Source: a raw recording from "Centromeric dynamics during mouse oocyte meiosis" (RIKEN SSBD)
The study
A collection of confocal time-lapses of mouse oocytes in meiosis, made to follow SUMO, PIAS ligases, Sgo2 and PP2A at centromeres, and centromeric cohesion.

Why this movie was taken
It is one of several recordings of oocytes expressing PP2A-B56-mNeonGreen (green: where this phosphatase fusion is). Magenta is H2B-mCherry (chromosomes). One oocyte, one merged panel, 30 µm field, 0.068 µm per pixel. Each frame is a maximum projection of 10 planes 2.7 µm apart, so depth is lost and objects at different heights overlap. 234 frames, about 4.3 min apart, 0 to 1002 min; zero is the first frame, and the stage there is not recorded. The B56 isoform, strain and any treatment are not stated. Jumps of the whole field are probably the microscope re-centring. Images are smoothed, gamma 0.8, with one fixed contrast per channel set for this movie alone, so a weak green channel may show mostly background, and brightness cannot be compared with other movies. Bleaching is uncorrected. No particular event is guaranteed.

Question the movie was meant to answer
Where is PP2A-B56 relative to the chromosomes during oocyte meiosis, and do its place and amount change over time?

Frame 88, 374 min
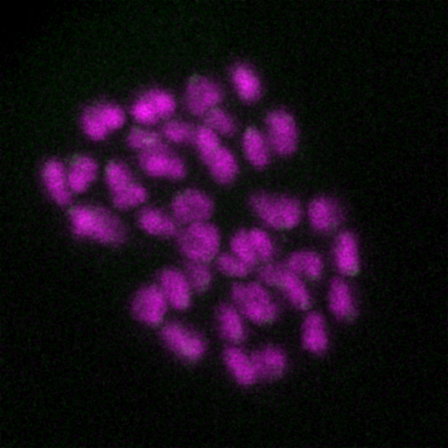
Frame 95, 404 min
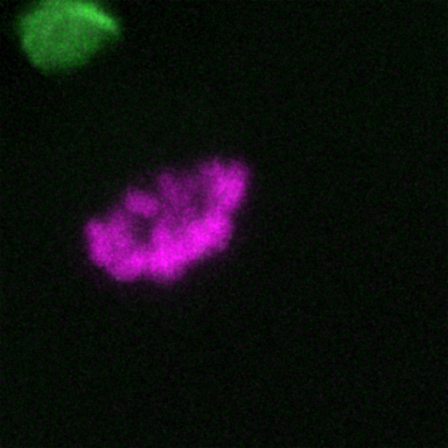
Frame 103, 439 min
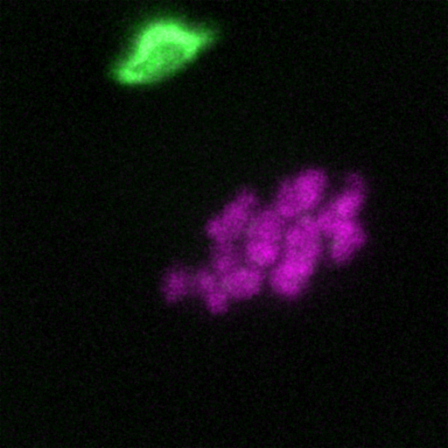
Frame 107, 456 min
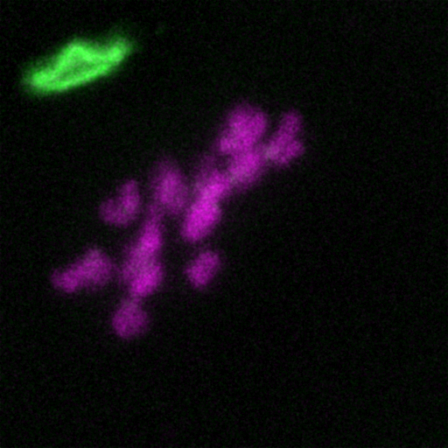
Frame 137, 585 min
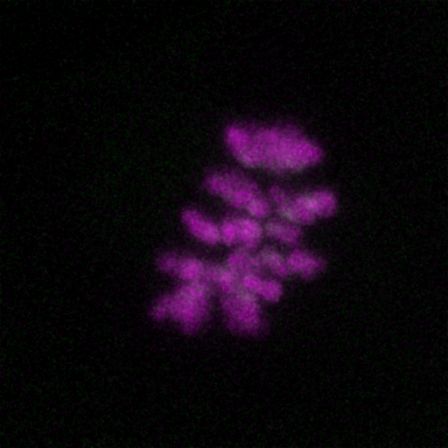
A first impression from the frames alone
PP2A-B56-mNeonGreen builds its brightest pool of the whole movie at the anaphase I midzone and midbody, not at centromeres. Seen: patches appear between the homolog sets by 378 min, one frame after the bivalents are split. They flatten into a disc about 17 µm wide at 387 min, narrow to about 7 µm by 400-404 min and brighten into a cap that outshines any chromosome until it leaves the field near 473 min. Established: B56 binds KIF4A at the somatic anaphase central spindle (PMC7108865), and centromeric Sgo2-PP2A protects Rec8. Inference: a large pool moves to the central spindle when CDK1 falls, too fast for synthesis alone, and may oppose Aurora B or Plk1 there. The meiotic midbody is a plausible second work site, outside what the centromere question anticipates. Overexpression of the fusion could exaggerate it.

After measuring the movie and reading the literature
Phosphatase PP2A-B56 gathers at the egg's midbody
In 3 of 3 mouse eggs that could be followed through the first meiotic division, a tagged subunit of a phosphatase known for guarding chromosome cohesion gathered within minutes on the spindle between the separating chromosomes and then in the compact body left between egg and polar body; in 2 of the 3 it clearly formed a cap there before becoming a ring.

No tag-only, mutant or microtubule movie exists here, so specific recruitment is inferred. What is seen is the place and timing of the tagged protein in 3 of 3 readable oocytes.

PP2A-B56 is watched in oocytes because, with Sgo2, it protects the cohesion that must survive meiosis I. Here its sharpest concentration is elsewhere: the middle of the anaphase I spindle.

In the main movie, bivalents separate at 370-374 min. One frame later, green patches lie between the two sets, with almost no histone signal in them. By 391 min they form a plate halfway (0.50) between the chromosome masses, about 2 µm thick and 16 µm wide. It is punctate, as bundles of overlapping microtubules would be (inference). It narrows to 7 µm by 404 min and becomes several times brighter than the retained chromosomes. Two other oocytes repeat this; a third other movie lost its chromosomes and tests nothing.

The compact body starts, in 2 of 3 oocytes, as a clear cap facing away from the egg's chromosomes (far/near up to 1.56 and 2.11). In the third the asymmetry is weak (to 1.19) and partly sideways. All three later show a ring or ellipse. Mouse oocyte midbodies are known to carry such a cap, with MKLP1 and RACGAP1, lost by late telophase I. RACGAP1 binds B56 in HeLa cells after Plk1 phosphorylation. KIF4A is another candidate.

Several measurements limit the claim. 'Brightest' holds per pixel, but total green on metaphase II chromosomes is level in L13 and larger in L9. Weak chromosomal foci remain through anaphase. L9's early peak is at 0.40. Late frames are clipped, and in L13 the body leaves the imaged depth just before its strongest cap. Projection cannot create the pool, which repeats and is unclipped at first, but a tilted ring could exaggerate the cap.

The interpretation is partly supported: recruitment to midzone and midbody fits. Opposition to Aurora B or Plk1, and movement rather than synthesis, are untested; cytoplasmic green did not fall in L14. Trapping of an overexpressed tag is the main rival.

The nearest opened paper places B56 at the HeLa midbody; another places it on the C. elegans oocyte central spindle. I found no report of it in the mammalian oocyte midbody, but the likely source paper could not be opened. This is a new case of a known kind.

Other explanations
1. Non-specific trapping of an overexpressed fusion or of mNeonGreen in the dense midzone/midbody (0.2). For: no tag-only control. Against, but not decisive: discrete puncta precede any compact body in 3 of 3 oocytes.
2. Local translation of the fusion at the midbody (0.05 as main cause). For: mouse meiotic midbodies are translationally active. Against: signal within about 4-8 min of separation, before a midbody forms. Could add to the late brightness.
3. Lagging chromosomes or lost centromeres (<0.01). Against: almost no red in the pool.
4. Projection, display or focus artefact: <0.02 for the pool's existence, as it repeats in 3 of 3 and is unclipped at first. For the cap about 0.25: a tilted ring seen in projection, with part outside the stack, could look one-sided (L13 depth loss, weak L9 cap).
5. KIF4A as the dock (known at the somatic anaphase central spindle): not excluded, may act together with RACGAP1. BUB-1-type docking as in C. elegans is less likely because no such metaphase pool between homologs is seen.
6. An Aurora B/C-linked B56 pool moving with the passenger complex: cannot be separated with these channels.

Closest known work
NEAREST: PMC5586252 (opened passages): HeLa; PP2A-C, A and B'γ1 at the midbody like Cyk4/RACGAP1; Plk1-dependent binding. Same: B56 at the midbody. Differs: somatic, symmetric, no cap.
PMC7787666 (opened passages): C. elegans oocytes; both B56 subunits on the anaphase I central spindle via BUB-1. Differs: worm, already between homologs at metaphase, no midbody cap.
PMC10602078 (opened passages): mouse oocyte midbody cap with MKLP1/RACGAP1. Same system and similar sequence; searching it for 'phosphatase' returned only a reference title on PP1.
PMC7108865 (opened passages): cites KIF4A-PP2A-B56 at the somatic anaphase central spindle.
PMC13689505 (opened passages): review of the ring-plus-cap meiotic midbody; no PP2A passage returned.
PMC7072534 (opened passages): mouse oocyte PP2A-B56 review; passages returned concern centromeres and kinetochores.
PMC12357305 (opened passages): B56 redirected to KIF4A in anaphase.
PMC6398977 (opened passages): B56 isoforms at centromere/kinetochore; midzone only in a reference title.
PMC6778137 (abstract only): PP1 in the somatic midbody.
LEFT AS NEW: tagged B56 at the midzone and midbody of a mammalian oocyte (3 of 3), and a clear cap in 2 of 3.

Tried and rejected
Whole-frame off-chromosome percentiles only located events; the on-chromosome trace is contaminated by the midbody near frames 96-109. L5 failed as a replicate. Punctum counts and sizes depend on threshold, view and detector floor, so no link to chromosome number is claimed. Cytoplasmic green rose in L14 and fell in L13 (3.6 at frame 102 to 1.6 at 106, after the field shifted), so it tests neither redistribution nor synthesis. The growth curve was rejected as a measure of amount because of clipping and depth loss. A three-dimensional test of the cap is impossible on projections, and its direction relative to polar-body chromosomes was not measured; 'away from the egg's chromosomes' assumes the retained set is the egg's.

